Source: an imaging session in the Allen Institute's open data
# Inhibitory neurons in mouse visual cortex keep signalling a still picture for more than a minute

A picture that stops changing might be expected to fade from visual cortex. Among the inhibitory neurons of this mouse it did not. The animal was early in training and licked so impatiently that it kept postponing its own trials, which left single striped patterns on the screen for up to 112 seconds. Its interneurons signalled the stripes the whole time. They even told apart two gratings of the same orientation, apparently by where the light and dark bars fell.

That fine distinction was steady for one orientation. For the other it wandered, and sometimes reversed, while nothing on the screen moved. On top of this picture the same cells carried two broader signals: a fast burst when the grating changed, and a rise when the resting mouse began to lick or walk.

## The cells and the task

Inhibitory interneurons release GABA and set how strongly, and when, their excitatory neighbours fire. Other work divides them into a few families. Parvalbumin (PV) cells inhibit cell bodies, and somatostatin (SST) cells inhibit dendrites. VIP cells mainly inhibit other interneurons, while neurogliaform cells, common near the surface, spread slow inhibition. Here all families made the calcium indicator jGCaMP8s, so the recording shows them together and cannot name the family of any cell.

The 464 cells lay under a patch of primary visual cortex 400 µm wide, in eight planes from 42 to 312 µm deep, roughly layer 1 to the bottom of layer 2/3. They were imaged about 11 times a second for an hour. Activity is given as the percentage change in fluorescence over baseline (ΔF/F), a slow and indirect measure of firing.

The head-fixed mouse, a young adult male, was free to run on a disc and faced a stationary grating. Now and then the grating turned by a right angle, with no blank in between, and a lick within a second earned water. Licking early restarted the wait. There were 171 changes, and the median grating stayed for 12 s.

Four gratings were used. Following the usual convention, I call 0° and 180° vertical, and 90° and 270° horizontal. The two "twins" in each pair share an orientation and presumably differ in the position of their bars. The images were not available to confirm either point.

The mouse changed over the hour. In the first 25 minutes it licked in short bouts about every 2.5 s and aborted 94% of its trials. It caught 28 of 29 changes, which means little with so much guessing. It then licked less and caught 52 of 72. In the last 17 minutes it ran hard and caught only 14 of 63. Nearly all licks registered then came at high speed and may be false contacts, but they too postponed changes.

## A still grating keeps its own pattern of activity

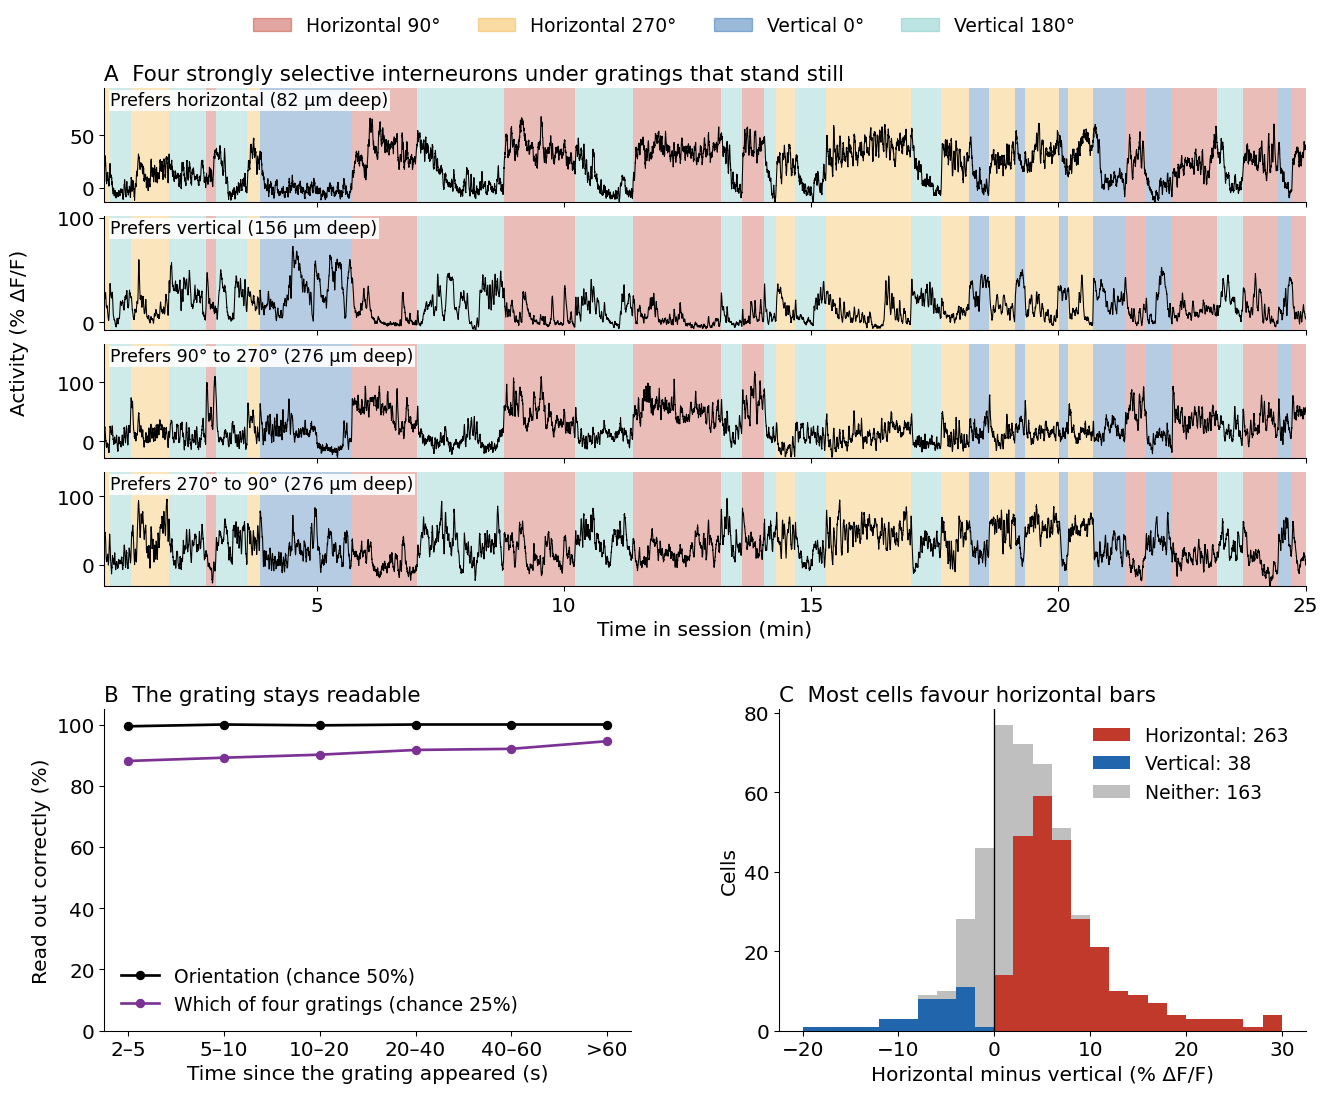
Long after a change, 414 of the 464 cells (89%) were more active under some gratings than others, allowing for running, licking and time in the session. The most selective cells stepped to a new level and stayed there for a minute or more (panel A).

One second of population activity revealed the orientation 99.8% of the time, from two seconds after a change onward, in stretches of the session not used to learn the pattern. It revealed which of the four gratings was present about 90% of the time. The mouse's movements alone gave 25%, which is chance. In the eight presentations that outlasted a minute, the cells still gave the orientation without error after the 60-second mark (panel B). Every depth carried the signal, and the 59 cells at 42 µm identified the grating 71% of the time by themselves.

The pattern formed slowly. The old orientation dominated for about 1.2 s after a change. In the 21 presentations longer than 40 s, the difference between orientations more than doubled between 2–5 s and 30–40 s. Slow clearance of calcium must explain some of this lag. There was also some fading: in the five longest horizontal presentations, the difference between twins had shrunk by about a third after 50 s.

The likely source is continuing visual drive, passed on by nearby excitatory cells and perhaps refreshed by small eye movements. Nothing here requires memory, since the grating never left the screen.

## Horizontal bars recruit more interneurons

The two orientations were far from equal (panel C above). Horizontal bars were preferred by 263 cells and vertical bars by only 38, and horizontal won in all eight planes. The population averaged 18% ΔF/F under horizontal gratings and 13% under vertical ones.

The mouse did run somewhat faster under horizontal gratings, 16 against 11 cm/s. But the imbalance remained when it stood still, with 252 cells against 17. It also survived subtracting the full glow of the neuropil, the mesh of labelled axons and dendrites around each cell, which left 224 against 55.

Many interneurons are known to pool input from excitatory neighbours with mixed preferences. Pooling would cancel individual quirks and preserve any bias those neighbours share, so a modest excitatory bias could become a large inhibitory majority. This is a guess, because excitatory cells were not recorded. The bias may also belong only to this patch of the visual field.

## Interneurons distinguish gratings of the same orientation

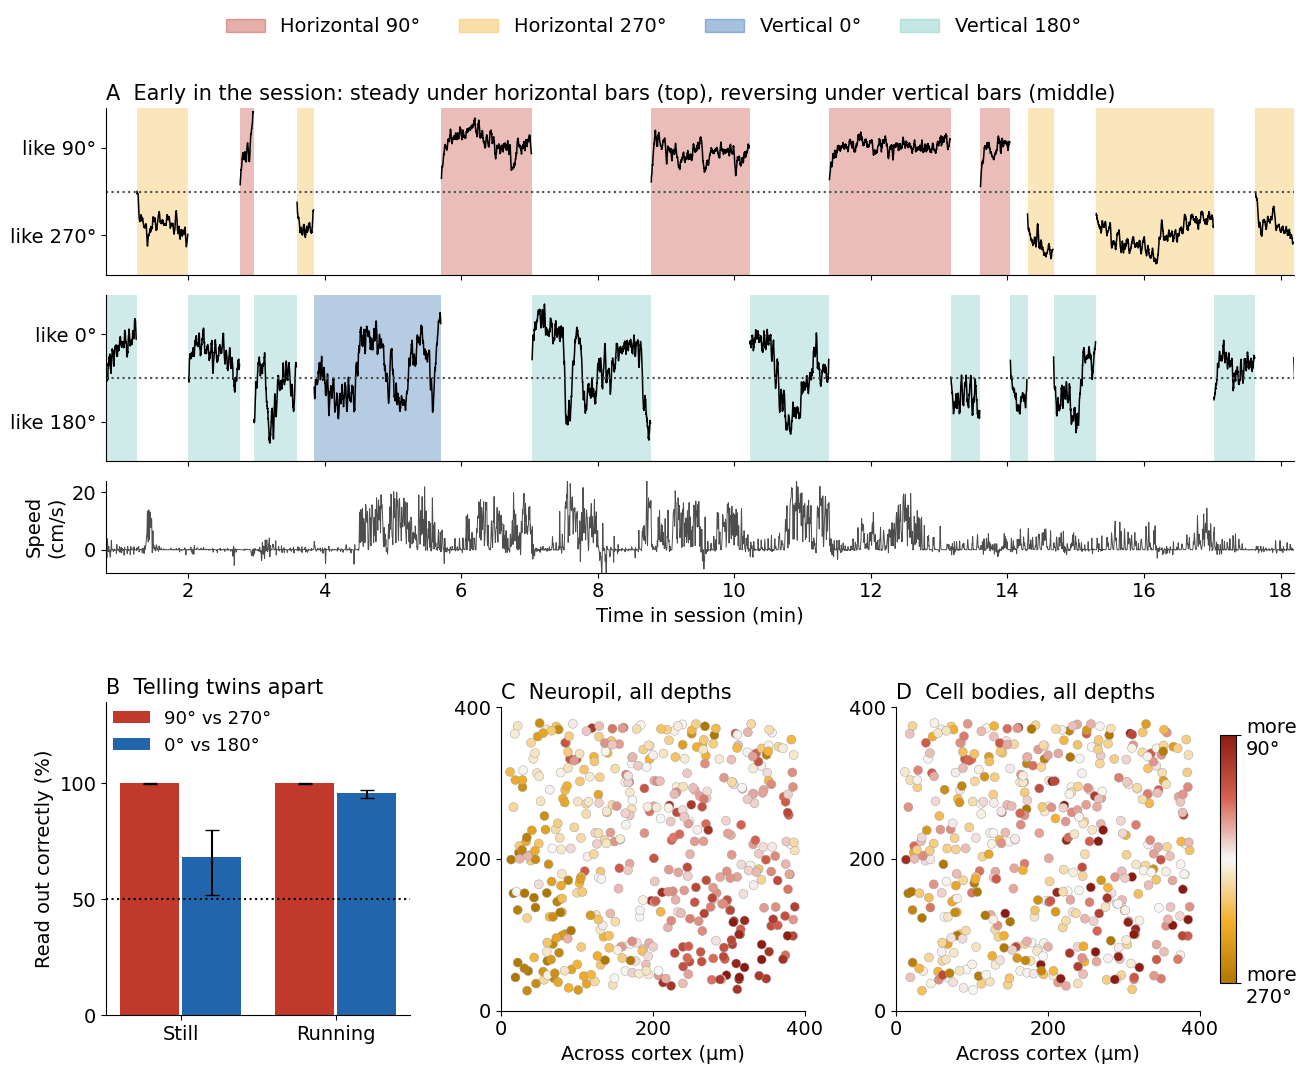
A cell that signalled only orientation would treat 90° and 270° alike. Yet 297 cells (64%) distinguished them, split almost evenly, with 150 preferring one and 147 the other. The median difference in these cells was 10% ΔF/F, and across all cells the twins differed at least as much as the two orientations did. Preferences in the first and second halves of the presentations correlated at 0.85.

These preferences formed a loose map. The neuropil leaned toward 270° on one side of the patch and toward 90° some 300 µm away (panel C, with colours relative to each plane's average). The neuropil at one depth could be predicted from that above and below it, with a correlation of 0.76.

Cell bodies followed the map much more weakly (panel D). Their correlation with neighbours at other depths was 0.30, where shuffled positions rarely exceeded 0.10. Two selective cells lying nearly one above the other agreed on their favourite only 54% of the time. Opposite preferences side by side are hard to explain by stray screen light or a shared haze.

Visual cortex maps the visual field, so the gradient may be the blurred image of a light and a dark bar lying across the tissue. Mouse visual cortex also has columns dominated by responses to light or to dark (Tring, Duan and Ringach, 2022), which could contribute. Either way, whatever pooling these interneurons do leaves a good deal of spatial detail intact.

## Under vertical bars the pattern wanders

The vertical twins behaved differently. Only 127 cells (27%) distinguished them over the whole session, and the population could swing from its 0° pattern to its 180° pattern under one unchanging grating, most strikingly early on (panel A above). Among presentations lasting at least 20 s, 10 of 27 vertical ones contained three or more consecutive seconds of each twin's pattern. None of 31 horizontal ones did.

The animal's state mattered. During running, the cells told the vertical twins apart about 96% of the time. At rest they managed about 70%, or 52–80% depending on how the pattern was learned (panel B, whiskers). For the horizontal twins they scored 100% in both states, so rest did not simply switch vision off. Cell by cell, preferences between the horizontal twins were much the same in quiet and running periods, with a correlation of 0.79. Preferences between the vertical twins during running bore little relation to those at rest in the first 25 minutes, but partly persisted through later rests, at about 0.6.

My best guess is that the eyes moved. Head-fixed mice shift their gaze mainly horizontally, by 10–20° on average (Meyer, O'Keefe and Poort, 2020). A sideways shift slides the eye along horizontal bars and changes almost nothing. The same shift carries it across vertical bars and can exchange light for dark. If gaze settles in one place during running and varies at rest, the results follow.

Eye position was not available to test this. Movement was also an imperfect predictor: it pushed the pattern in the expected direction in about 20 of the 27 long vertical presentations. If the guess is right, some of what looks like a running effect on cortex is really a change in the image on the retina.

## A change excites most cells and suppresses a few

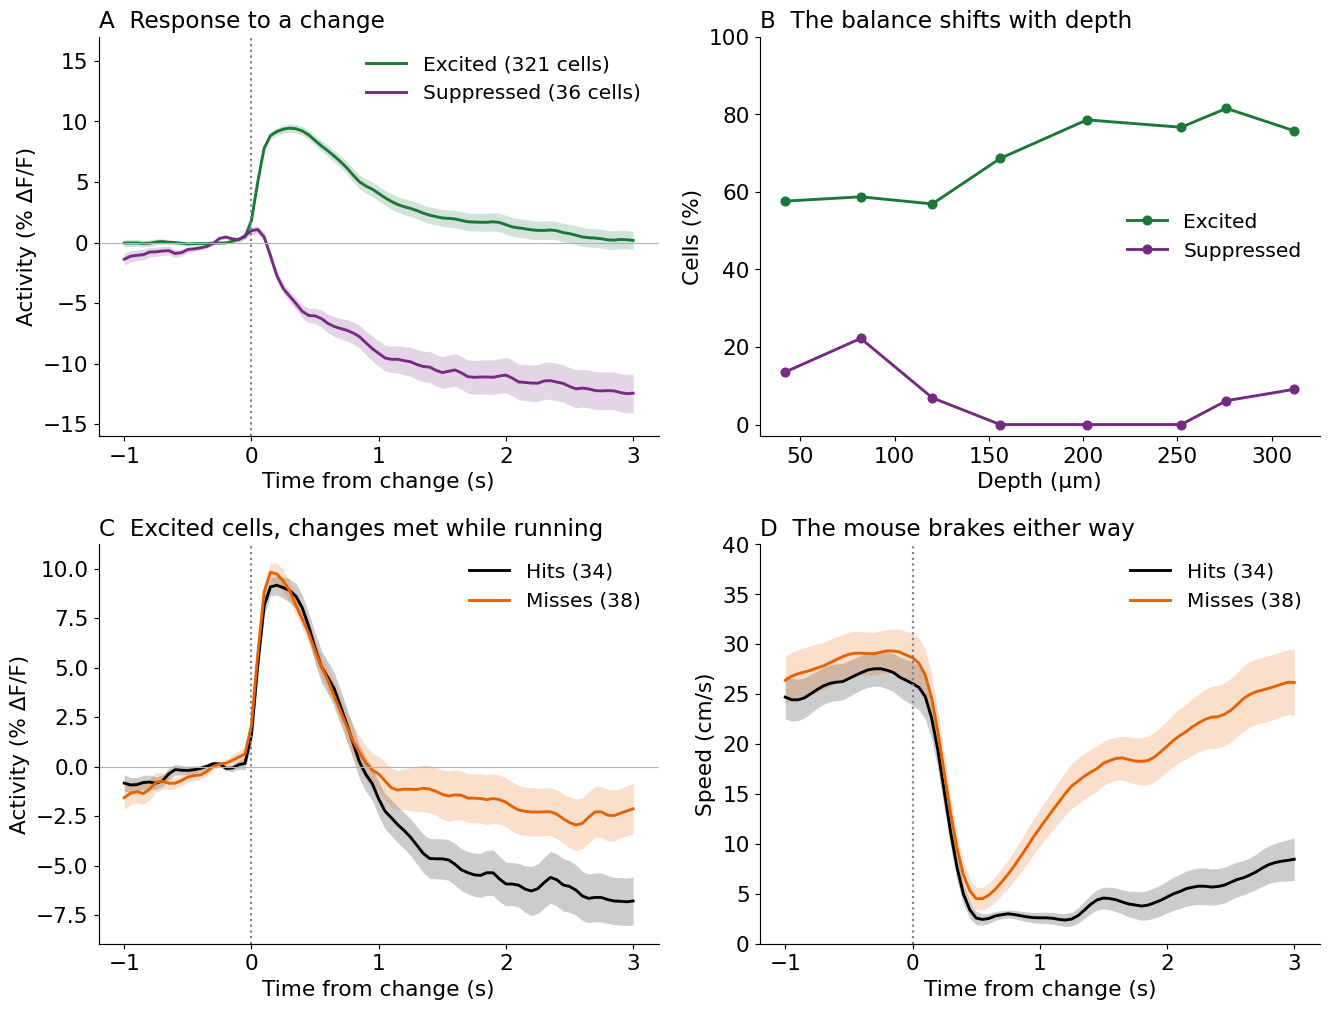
Within half a second of a change, 321 cells (69%) became more active (panel A). Their signal rose within a tenth of a second and peaked at about 9% ΔF/F. Sham changes, in which the grating stayed put, and spontaneous halts in running produced little or nothing comparable.

This burst was much less choosy than the held pattern. It was about the same size in both directions of change. Of the cells that preferred horizontal bars in the long run, 84% rose on average even when horizontal gave way to vertical. The signal then halved by 0.6 s if the new bars were vertical, but took 3 s if they were horizontal. The population first reported that something had happened, and then settled into reporting what was there.

The burst recruited 60% of cells in the upper four planes and 78% in the lower four (panel B), and the median response tripled, from 2.1% to 6.8%. The difference survived full neuropil subtraction. Fast feedforward excitation of PV cells, which are scarce near the surface, could explain it, but so could optics. The response's size stepped up exactly where one imaging beam gave way to the other, with no trend within either set of planes, and running signals were also larger in the lower set.

Another 36 cells (8%) were suppressed, about 20 of them within 0.3 s. Of the 36, 26 lay in the top three planes, where they made up 14% of cells, against 4% below. They fell in both directions of change and, on average, stayed low for seconds. Thirty were also running-activated, but the mouse's slowing explains only a small part of their decline. The early dip was absent at spontaneous halts, and it persisted at about a third of its size when the mouse was already still.

VIP cells are known to be activated by running and suppressed by high-contrast gratings (Millman and colleagues, 2020). The suppressed cells could be VIP or layer 1 cells inhibited by the burst in their neighbours.

## Missed changes still reach the cortex and the legs

The excited cells responded to virtually every change as a group. Their early response averaged 7.5% on the 94 hits and 7.6% on the 70 misses; the other seven changes came with free water. Hits and misses met while running overlapped almost exactly for the first 0.8 s (panel C above). At rest, misses gave a somewhat smaller response, 5.1% against 7.1%, but outcome made no reliable difference once speed, grating and time were taken into account.

The mouse's legs agreed with its cortex (panel D). When a change arrived during running, the animal halved its speed on all 34 hits and on 36 of 38 misses, typically within 0.3 s. At comparable moments without a change it did so only about a third of the time. After a hit it stayed slow, and after a miss it soon ran on.

At least while it was running, then, the mouse was not failing because the change went unregistered. The braking could be a learned preparation to drink or a reflex that bypasses cortex. The missing step was the lick, perhaps because thirst had waned.

## Licking and walking lift nearly the whole population

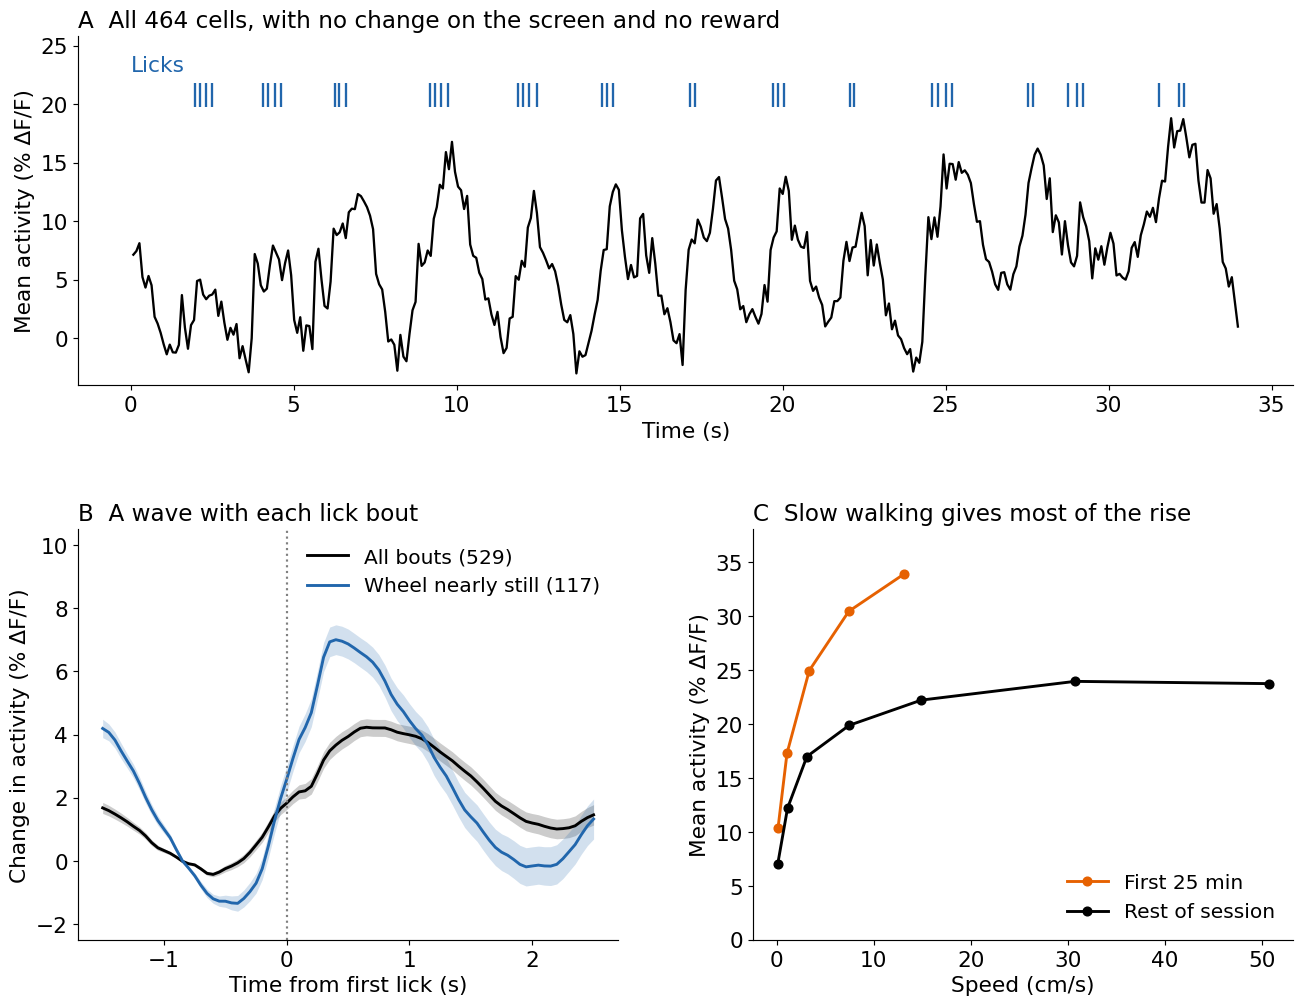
Early in the session, the interneurons rose and fell with the mouse's guessing. Unrewarded lick bouts came with waves of activity, although the screen had not changed (panel A). Across 529 such bouts, 383 cells (83%) were activated. The wave began about 0.3 s before the first lick and was half grown at tongue contact. It peaked 0.65 s later at about 4% ΔF/F, well after the typical 0.2-s bout had ended (panel B). With the wheel nearly still it reached 7%, comparable to the response to a real change. Bouts that interrupted walking, roughly a third of the total, brought no wave. Activity was already high then, so licking and walking may draw on a shared drive.

Licking probably also shook the brain. A sharp deflection at the moment of licking tracked each cell's sensitivity to slow drift in focus, so I do not trust the few cells that seemed suppressed. The slower wave was only weakly related to that sensitivity and was positive in 95% of cells.

Running activated 410 cells (88%) and suppressed just one. The effect saturated early (panel C). After the first 25 minutes, mean activity was 7% at rest, 17% at a shuffle of 2–5 cm/s, and 24% at 20–40 cm/s, with no further rise at higher speeds. Slow walking went with more activity early in the session than late, 30% against 20% at 5–10 cm/s. Falling arousal or a drifting baseline could explain that.

This broad activation fits earlier evidence that locomotion activates PV, SST and VIP cells alike when a stimulus is present (Pakan and colleagues, 2016). It does not fit a simple scheme in which running silences one large family. Cholinergic axons in visual cortex carry a nearly on-or-off locomotion signal (Yogesh and Keller, 2024), which makes acetylcholine a candidate for the saturating rise. Saturation of the indicator could add to it. Whether the lick wave reflects arousal, a motor command or expectation of water cannot be told here.

## Few cells are sparse, and almost none are idle

Most interneurons were busy. The median cell sat clearly above its own floor roughly 40% of the time. It produced about two large swells a minute, each lasting about 2.4 s and rising about 50% ΔF/F. These are probably episodes of raised firing and not single spikes. The change response was widely shared too, with the strongest tenth of cells supplying 37% of the summed rise.

At the sparse end of a continuum, 18 cells had long quiet stretches broken by large events lasting several seconds. Seventeen of them lay at 120 µm or shallower, and ten in the top plane. They may be layer 1 types that need strong long-range or neuromodulatory input to fire.

Only 17 cells (4%) showed neither a change response nor a grating preference, and most of those followed licking or running. Truly silent cells may never have been detected, so these fractions describe the visible population.

## What this session adds

In this patch of one mouse's cortex, interneuron activity was both general and specific. Changes and movements raised activity in most interneurons together. Beneath those shared swings, the same cells kept signalling the image for as long as it stayed on the screen. Excitatory neurons here therefore probably receive a different background of inhibition for each grating, even a minute after it appears. One session cannot say whether training built any of this, or whether it was there before the mouse first licked for a grating.

